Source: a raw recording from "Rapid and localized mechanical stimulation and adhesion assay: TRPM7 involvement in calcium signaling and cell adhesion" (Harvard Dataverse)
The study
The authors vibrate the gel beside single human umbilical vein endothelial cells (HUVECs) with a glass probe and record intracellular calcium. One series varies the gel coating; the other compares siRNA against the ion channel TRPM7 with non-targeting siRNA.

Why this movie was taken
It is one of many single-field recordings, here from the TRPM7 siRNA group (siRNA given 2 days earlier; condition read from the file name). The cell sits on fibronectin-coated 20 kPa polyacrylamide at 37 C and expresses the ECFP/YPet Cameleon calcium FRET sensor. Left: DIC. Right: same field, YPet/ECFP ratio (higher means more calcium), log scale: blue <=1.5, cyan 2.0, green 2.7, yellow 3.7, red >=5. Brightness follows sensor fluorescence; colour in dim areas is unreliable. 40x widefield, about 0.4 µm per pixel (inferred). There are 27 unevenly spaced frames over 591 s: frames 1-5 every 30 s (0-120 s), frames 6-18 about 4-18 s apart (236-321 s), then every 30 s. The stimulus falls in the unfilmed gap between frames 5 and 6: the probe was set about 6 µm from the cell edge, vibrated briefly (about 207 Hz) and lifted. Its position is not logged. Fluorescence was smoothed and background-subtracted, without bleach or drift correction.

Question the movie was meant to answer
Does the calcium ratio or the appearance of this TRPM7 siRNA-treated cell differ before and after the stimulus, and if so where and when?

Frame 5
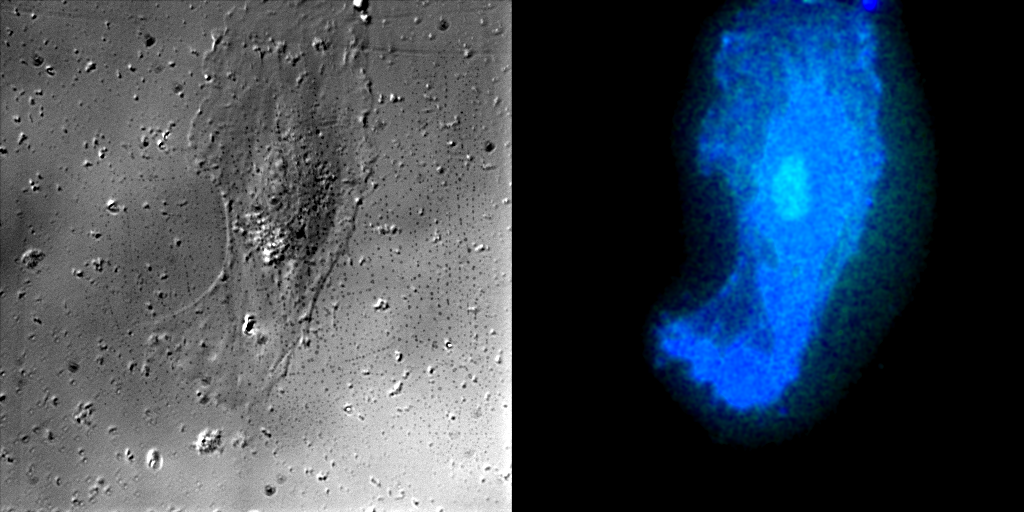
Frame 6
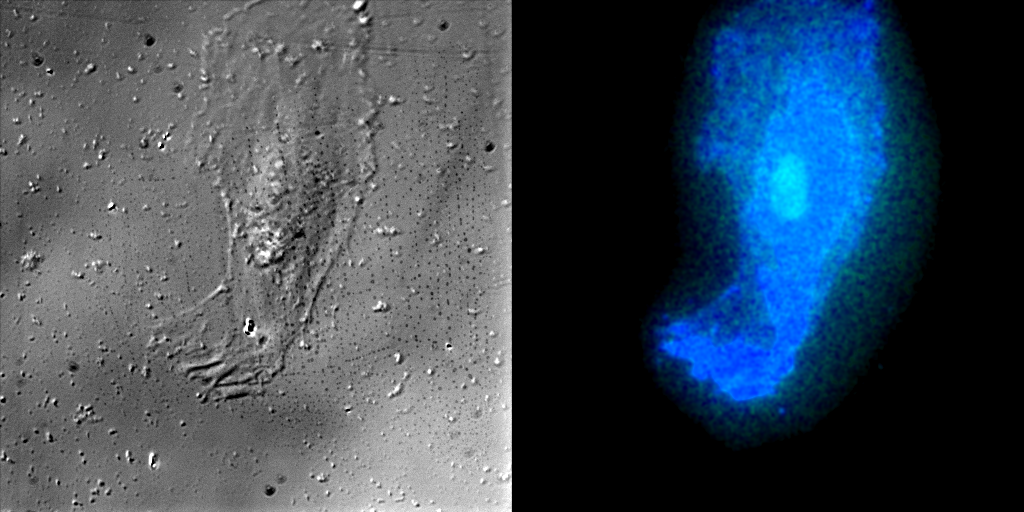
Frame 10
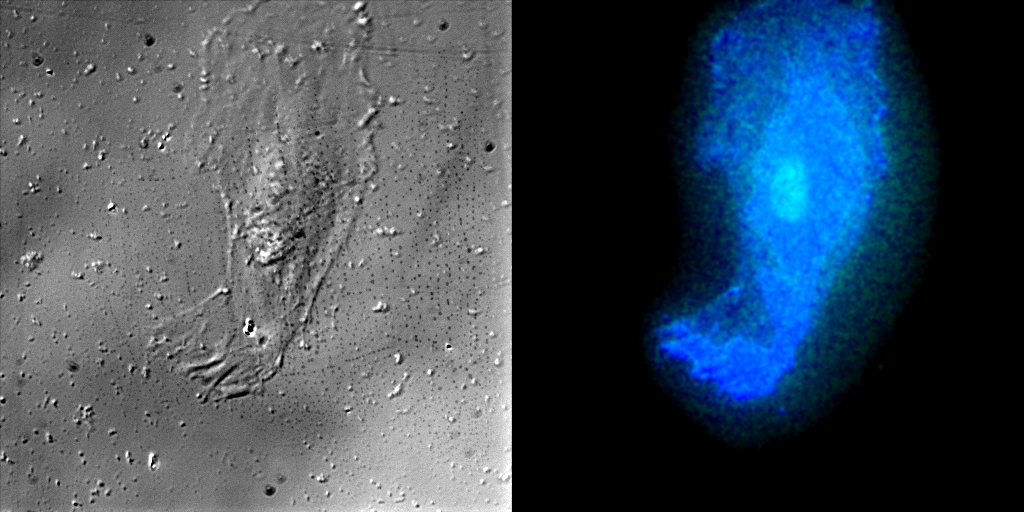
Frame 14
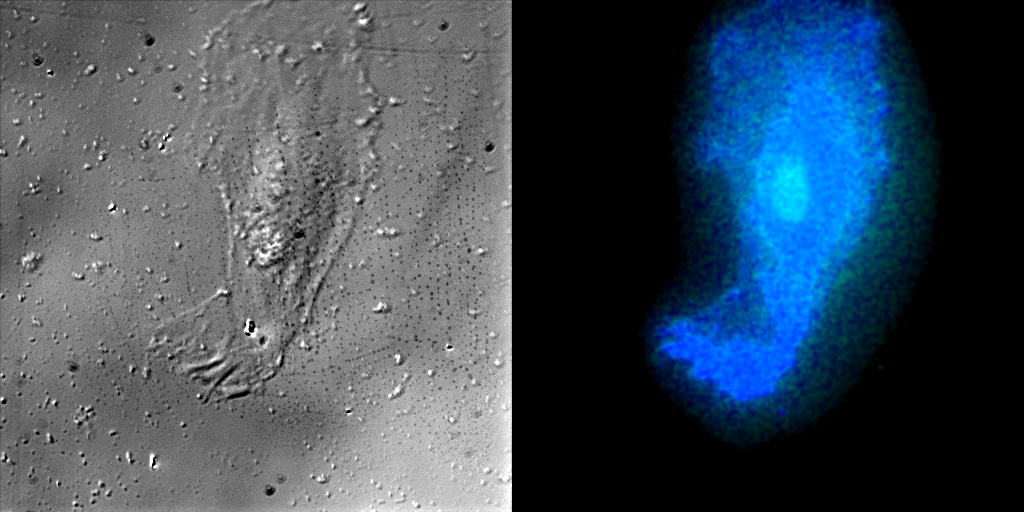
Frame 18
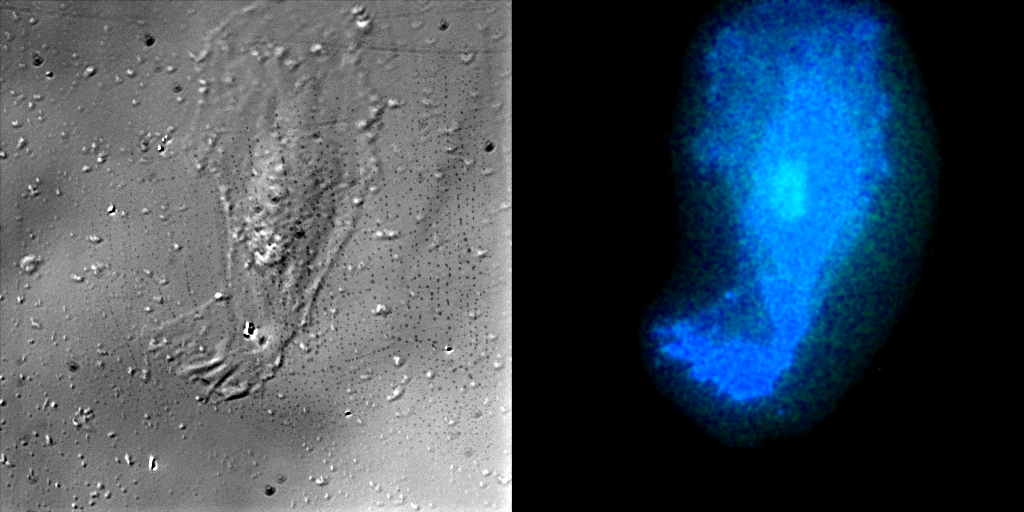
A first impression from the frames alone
Large, lasting collapse of one adhesive sheet with no resolvable calcium rise in the same cell. Seen: between frames 5 and 6 (120 to 236 s) the flat fan becomes a folded sheet with its margin drawn in, while the ratio in fan, body and nucleus stays near its previous value and no wave follows. Known: endothelial cells often answer gel or adhesion deformation with calcium entry and ER release. Inference: this cell may have taken the strain as adhesion loss and buckling instead of building membrane tension, so a mechanosensitive channel may never have been loaded. Adhesion yield could thus be a variable that sorts responders from non-responders, independently of knockdown. A transient that ended in the 116 s gap remains possible.

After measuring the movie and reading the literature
Cell edge wrinkles without a visible calcium rise
After a probe shook the gel beside it, one edge of this blood-vessel cell was drawn in by a few micrometres and stayed wrinkled with no clear calcium rise once filming resumed, but of the two cells (of six viewed) whose edge wrinkled on the presumed probe side, the other showed a strong calcium rise at the wrinkle, so wrinkling alone does not explain the silence.

What could not be tested comes first: the vibration was not filmed, nothing reports adhesion or membrane tension, and six cells cannot support a correlation. The proposed mechanism is therefore untested, and the one comparison available came out against it.

Endothelial cells on soft gels usually answer a brief local vibration with a calcium rise strongest near the probe. The first reader saw the lower fan of one cell wrinkle across the stimulus gap while calcium seemed unchanged, and proposed that giving way had spared its channels from tension.

The wrinkling is real. The fan is flat in frames 1-5 and ridged from frame 6 onward. Its DIC texture jumps from about 19 to 33 and stays there while control patches barely change. Debris beside this margin vanishes in the same interval, suggesting the probe's position (inference). 'Large collapse' is too strong: the lower margin drew in about 7-12 pixels after drift, roughly 3-5 um, the lateral margin stayed, and the fan was already shrinking.

Calcium shows no clear rise. Nucleus, body and fan continue a slow climb, and five 50-pixel regions stay within 4% of baseline through frame 18. Against complete silence, the most changed 1% of the cell steps up to 4-6%, and a rim spot reaches 1.80 in one frame. That spot flickers on a moved edge, so I read it as an edge effect. The same code finds local transients of 46-77% in three other movies after gaps of 76-149 s, so a comparable signal would probably have been seen unless filming resumed late.

Of two cells with a folded margin, one is silent and one responds. In NONTARG-D1-C5 the stimulated margin draws in and forms a lasting ridge, and calcium there rises about 60%. Of four cells not seen to fold, two show a local transient and two do not. Folding thus neither prevents a response nor is needed for its absence. A graded effect remains possible.

I favour two separate facts: a loosened thin margin and a weakly responding cell. Direct probe contact may have made the fold. The weak response has ordinary candidates: heterogeneity, knockdown, or heavy sensor expression. The three smooth-signal cells lack local transients and the three grainy ones have them, a confound with date and treatment.

The source paper already links adhesion, force transmission and calcium for groups of cells, and the earlier device paper reports manual stretch without a calcium response. What is left as new is one description with one counterexample, of low interest.

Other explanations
These are not mutually exclusive, so probabilities do not sum to 1.
1. Adhesion yield spares the channels from tension (first reader): about 6%. For: fold and silence coincide in 1 cell; low-adhesion gels weaken calcium in the source. Against: NONTARG-D1-C5 folds and responds at the fold; no tension or adhesion was measured; the source's result is explained by poorer force transmission without folding. 
2. A transient finished in the 116 s gap: about 20%. For: the exact delay is unlogged. Against: the paper says imaging resumed immediately, and three movies with gaps of 76-149 s still show the transient. 
3. Calcium blunted by heavy sensor expression: about 25% as a contributor. For: the three smooth, apparently bright cells (main, TRPM7-D2-C2, TRPM7-D1-C2) lack a local transient; the three grainy ones have it. Against: D2-C2 rises about 20%; expression is inferred from graininess because mean display brightness is similar in all six; confounded with date and siRNA. 
4. TRPM7 knockdown: a plausible contributor, not testable in one cell. Against it as a full cause: TRPM7-D1-C1 responds locally, and the group mean falls only to 80%. 
5. Focus or DIC change mimicking folds: under 5%, against the control patches and the moved fluorescence margin. 
6. Direct probe contact or sweep rather than gel strain made the fold: about 30%, not excluded. 
7. Ongoing spontaneous retraction of the fan, coinciding with the gap: about 10% for the fold. For: shrinkage already under way. Against: no ridges in frames 1-5 and a stable pattern from frame 6.

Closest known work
Nearest, opened: PMC4422584, same cells, stimulus and sensor; adhesion scales calcium response at group level. Left as new: only the single-cell description of a folded margin with no clear calcium rise, and its counterexample. 
Opened by search terms: PMC3203865, the earlier vibration device on HUVECs; control cells responded globally (80%) or locally (20%), and manual stimulation of the same stretch magnitude gave no calcium response (data not shown there). So gel deformation without a calcium rise is already reported; no margin folding in the passages returned. 
Search results only, not opened: PMC6857480 (cell detachment under shear, review); PMC11550887 (indicators buffer calcium, review). 
No paper was found linking margin buckling to calcium non-response; the search covers titles and abstracts only.

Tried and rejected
Focus or illumination artefact for the folds: rejected by control patches. Clipping at the blue end hiding a rise: rejected. Rim ratio as a calcium transient: disfavoured, not excluded. Whole-fan collapse: rejected. My earlier draft called the counterexample's fold 'milder'; withdrawn, since it has one ridge but its retraction was not measured and looks at least as large by eye. 
Could processing have produced it? These are single-plane widefield frames, with no projection or averaging, so the DIC folds are not a processing product. Smoothing (1.5 px), 8-bit colour and my hue-to-ratio decoding can hide or create changes of a few percent, especially at edges, but not a 45-77% transient. About a third of cell pixels are saturated in brightness, so brightness was not used as a calcium or thickness measure; the margin depends on a display threshold, and DIC supports it independently. The unfilmed gap could hide a transient. 
Not run: fold-versus-response correlation; six cells are too few.

